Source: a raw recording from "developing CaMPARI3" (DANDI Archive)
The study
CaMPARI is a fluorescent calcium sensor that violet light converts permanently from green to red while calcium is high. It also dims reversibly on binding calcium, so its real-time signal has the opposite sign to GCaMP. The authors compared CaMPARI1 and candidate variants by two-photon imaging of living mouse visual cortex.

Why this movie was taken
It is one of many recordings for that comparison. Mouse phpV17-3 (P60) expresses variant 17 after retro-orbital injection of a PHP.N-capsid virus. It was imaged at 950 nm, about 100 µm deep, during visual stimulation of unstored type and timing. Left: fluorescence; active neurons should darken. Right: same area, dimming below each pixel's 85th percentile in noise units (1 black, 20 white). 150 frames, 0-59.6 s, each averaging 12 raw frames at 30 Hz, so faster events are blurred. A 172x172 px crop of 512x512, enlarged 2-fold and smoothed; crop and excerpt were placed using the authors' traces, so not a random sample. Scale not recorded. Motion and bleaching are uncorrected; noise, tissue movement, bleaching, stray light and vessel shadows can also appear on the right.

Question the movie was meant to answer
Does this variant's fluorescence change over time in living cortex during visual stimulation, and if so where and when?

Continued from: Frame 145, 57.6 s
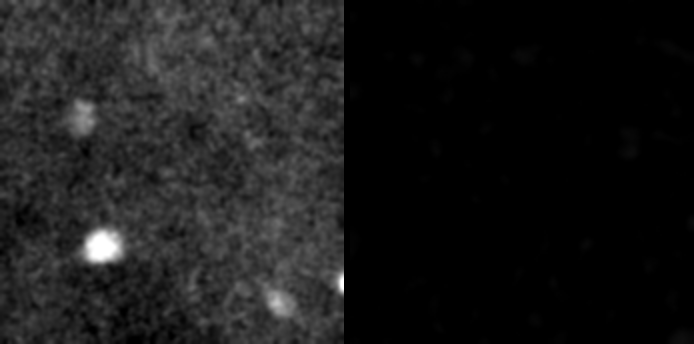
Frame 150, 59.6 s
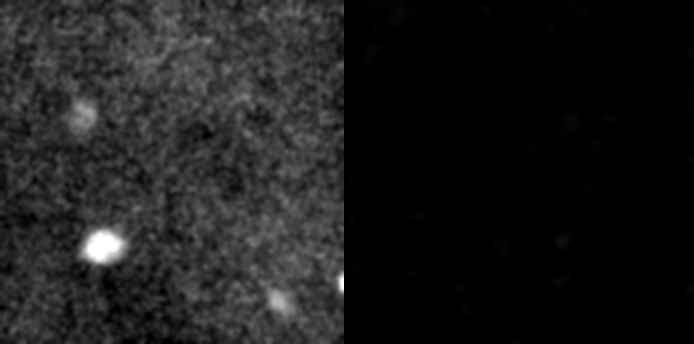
The intense neuron ends the recording quiet, with somatic calcium probably at its resting level and most of its sensor calcium-free. Its soma stays bright and the dimming map shows nothing over it. The cell body looks slightly broader than at 57.6 s, but its centre has reached the display limit and the neuropil's texture shifts too, so extra brightness and a small focus change are likelier than cell swelling.

The neuropil is at its brightest of the minute, and neither faint soma responds. The next beat of the 8 s rhythm would fall just after the end.

Over the minute, the variant reports reversible dimming convincingly in this one neuron: two large episodes, strongest near 9 and 15.6 s, then smaller ones to about 44 s. Calcium during spiking is the best explanation. The first four neuropil dips, 8 s apart, coincide with rises in this neuron, which favours a visual contribution, but later rises fall off the beat, and without stimulus times or electrical recording neither visual drive nor spike number can be assigned. The upper faint soma's dips with the neuropil may be a small response; silence in the lower one is unproven because its signal is weak.

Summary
CaMPARI variant 17 reports calcium in upper-layer cortical neurons. Spikes probably open voltage-gated channels, calcium binds the sensor's calmodulin domain and the cell dims. Pumps, exchangers and ER uptake then clear calcium, and the sensor brightens as it unbinds.

One strongly fluorescent neuron shows this cycle repeatedly. It starts near its bright reference, begins to dim at 4.4 s and clearly from 5.6 s, is about 29% dimmer at 9.2 s and recovers sharply from 10.0 to 11.2 s. Before full recovery, it dims again from 12.0 s to a second peak near 15.6 s and clears most of that load by 20.4 s. Smaller rises follow, near 22 and 25.6 s, around 29–34 s, briefly at 41.6 s and near 44.0 s. From 46.4 s it stays close to rest, apart from a trace near 52 s that focus drift could explain. Firing that varies and then wanes is the likeliest cause, but spikes were not measured.

The neuropil dims at about 8 s intervals, by 2–5% near 4, 12, 20 and 28 s and much less afterwards. The upper faint soma dips with it, by 5–10% and more than the neuropil in the first three cycles, and may have a small calcium response of its own. The lower faint soma shows no clear response.

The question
Yes for change, place and time; the link to vision is suggested but not shown, so the movie answers the question partly. The variant's fluorescence changes reversibly in the intense neuron's soma. At 8.0 s the soma is dull and its map near white; at 15.6 s it peaks again. It is partly recovered at 17.6 s, modestly dimmed at 31.2 s, and bright with an empty map at 59.6 s. Recovery in place, outlasting the neuropil's dips and absent from the lower soma, argues against bleaching, field-wide light loss or movement as the main cause.

The neuropil's 8 s beat also appears at the same times in a recording from another mouse, so it probably follows the stimulus schedule. Published recordings of this kind used 4 s gratings in eight directions, repeated five times, with 4 or 8 s of grey between (PMC9871923); forty 8 s cycles would last 320 s, matching the full recording's 321 s. Three further recordings, two of which start later in their sessions, show no clear beat. The intense neuron starts to dim within about half a second of the first four beats but not the later ones. Without logged stimulus times, visual drive cannot be separated from spontaneous firing, blood-flow changes or stimulus-linked movement, and one clearly responding cell cannot rank this variant.

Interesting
1. The intense neuron's episodes shrink and then stop. If each 8 s beat is a different grating direction, this may be direction tuning, with the first stimuli preferred and later ones not; adaptation or falling arousal are alternatives. The decline is clear, its cause a guess. Aligning the rest of this recording to the 8 s cycle would test it, since a tuned cell should respond again when its preferred direction returns.

2. The neuron clears its second load more slowly than its first, with a late acceleration near 19 s, and clears its last load faster than either. Purified CaMPARI1 releases calcium at 0.29 per second, a time constant near 3.4 s (PMC6202339). The first recovery is about that fast, but the last takes nearer 1.4 s, so such slow unbinding cannot set every decay here. Firing that tapers during the slower ones fits, with moderate confidence, since focus drift may distort the curves and this variant's own rate is unknown. Cell-attached recording during imaging would show whether spikes continue.

3. At 8.0 s the active soma looks nearly as dull as the faint somata. Faint cells might therefore hold persistently calcium-bound sensor rather than little sensor. This is speculative; uneven gene dose or a soma lying out of focus is simpler, and the upper one still dims further, so its sensor is not saturated. A co-expressed calcium-insensitive marker would give sensor dose, and silencing activity should brighten cells whose calcium depends on firing. Violet light given at rest should convert calcium-loaded cells much more than silent ones with little sensor.

